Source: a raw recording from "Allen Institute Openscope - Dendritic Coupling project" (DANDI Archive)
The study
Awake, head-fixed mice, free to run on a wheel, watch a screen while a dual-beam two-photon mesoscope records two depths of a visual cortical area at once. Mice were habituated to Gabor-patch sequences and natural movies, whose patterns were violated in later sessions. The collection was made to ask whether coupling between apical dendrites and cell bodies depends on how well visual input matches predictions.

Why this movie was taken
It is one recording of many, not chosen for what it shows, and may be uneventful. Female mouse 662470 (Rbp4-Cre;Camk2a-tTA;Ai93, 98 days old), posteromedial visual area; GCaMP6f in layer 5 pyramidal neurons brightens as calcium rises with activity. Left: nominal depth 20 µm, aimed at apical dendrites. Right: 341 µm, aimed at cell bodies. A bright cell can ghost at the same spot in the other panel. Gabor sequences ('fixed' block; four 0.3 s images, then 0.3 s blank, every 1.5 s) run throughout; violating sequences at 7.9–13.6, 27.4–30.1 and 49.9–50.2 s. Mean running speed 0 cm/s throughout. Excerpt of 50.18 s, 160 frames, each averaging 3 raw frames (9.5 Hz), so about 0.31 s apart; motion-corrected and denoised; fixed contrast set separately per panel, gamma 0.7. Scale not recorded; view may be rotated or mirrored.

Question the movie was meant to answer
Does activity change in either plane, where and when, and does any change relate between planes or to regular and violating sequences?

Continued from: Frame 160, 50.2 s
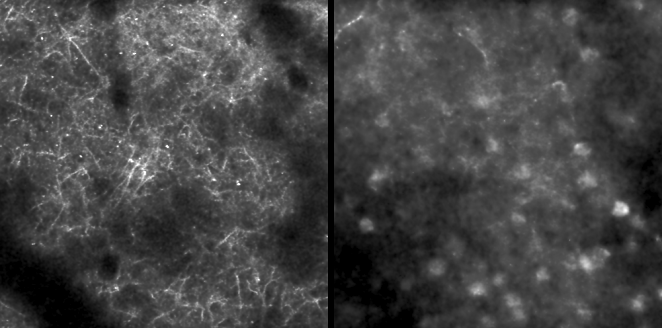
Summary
Layer 5 pyramidal neurons receive input on basal dendrites and on tufts near the surface; spikes and dendritic calcium events can link these compartments. GCaMP6f reports the resulting calcium, not single spikes.

Throughout this stationary recording, activity was sparse and passed between cells. The long-bright soma saturated the display in bursts from 4.7, 7.9 and 38.8 s; the last was renewed at about 40.1 s and still clearing at 42.0 s. Its neighbour surged separately at 15.8, 20.2 and 32.8 s. Other somata fired briefly, some more than once, including a mid-field cell (18.9, 47.7 s), a far-side cell (9.8, 47.0 s) and two lower-field neighbours (28.4 and 48.0 s).

Tuft segments flashed mostly for under a second. Some coincided with deep activity (1.3, 9.5, 17.0, 18.9, 28.4, 36.3, 42.3 s); others lacked a clear somatic partner (2.2, 22.7, 31.6 s). Between events both planes returned near baseline, as at 25.2 s, so neither showed lasting, widespread recruitment.

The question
Partly answered. Activity clearly changes in both planes: compare somata at 0.0, 15.8, 28.4, 42.0 and 50.2 s, and tuft segments at 9.5, 28.4, 31.6 and 44.5 s.

The relation between planes is mostly unresolved. Overall activity in the two planes is hardly correlated. Most coincidences did not recur: the mid-field, far-side and lower-edge somata fired again without the tuft segments seen with them before, and the straight tuft dendrite fired at 2.2 s without its 36.3 s partner. One match did recur, scattered tuft segments with a lower-field soma at 1.3 and 42.3 s, and another was strong but single (28.4 s). These are the best candidates for a shared neuron; common input and chance remain possible. In primary visual cortex about 40% of somatic events faded before the tuft, while tuft events without a somatic event were rare (PMC6974354), so failed repeats in the tuft are weaker evidence than tuft events without the soma. The patch matching the long-bright soma is probably a ghost.

No violation effect is evident. Deep events began at about 1.3 per second during violations and 1.6 per second during regular sequences; tuft events at about 1.0 and 0.7. Neither difference exceeds what shifting the block times produces. Deep activity covers more area during violations, mainly because of the 7.6–10 s cluster, whose dendritic part began before the violation. The 28.4 s event falls in the second block, but strong bursts at 15.8, 39.1 and 47.7 s occur during regular sequences, and the final violation barely fits. Event onsets show no locking to the 1.5 s cycle, though weak locking would be missed. Weak modulation would need analysis over many trials.

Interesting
1. Adjacent somata acted independently: the long-bright cell stayed nearly steady while its neighbour surged, and the reverse occurred at 39.1 s. They may have different tuning or belong to different layer 5 subtypes. Confidence is high for these events, low for the cause. Test with tuning measurements, trace correlations and projection labelling.

2. The upper-corner straight deep process brightened repeatedly (7.6, 14.8, 26.8–27.8, 34.4, 38.5, 42.3, 46.7, 49.2–49.9 s), sometimes with beads. It stayed at baseline when the node beside it flashed at 3.5 s, so it probably belongs to a different neuron. One recurrently active dendrite or axon could explain this. Confidence is moderate that it is the same process, low on its identity. Test with a volume stack and sparse labelling to trace it to its soma.

3. The long-bright soma stayed bright between bursts and cleared over several seconds after its last burst, whereas its neighbour lost most of its signal in about a second, with a small remainder lasting two or three. Tonic firing, high indicator expression with stronger calcium buffering, or simply a longer burst (its ghost peaks again at 40.1 s) could explain this. Confidence is moderate for the difference, low for the cause. Test with unsaturated traces, targeted electrophysiology and an expression marker.

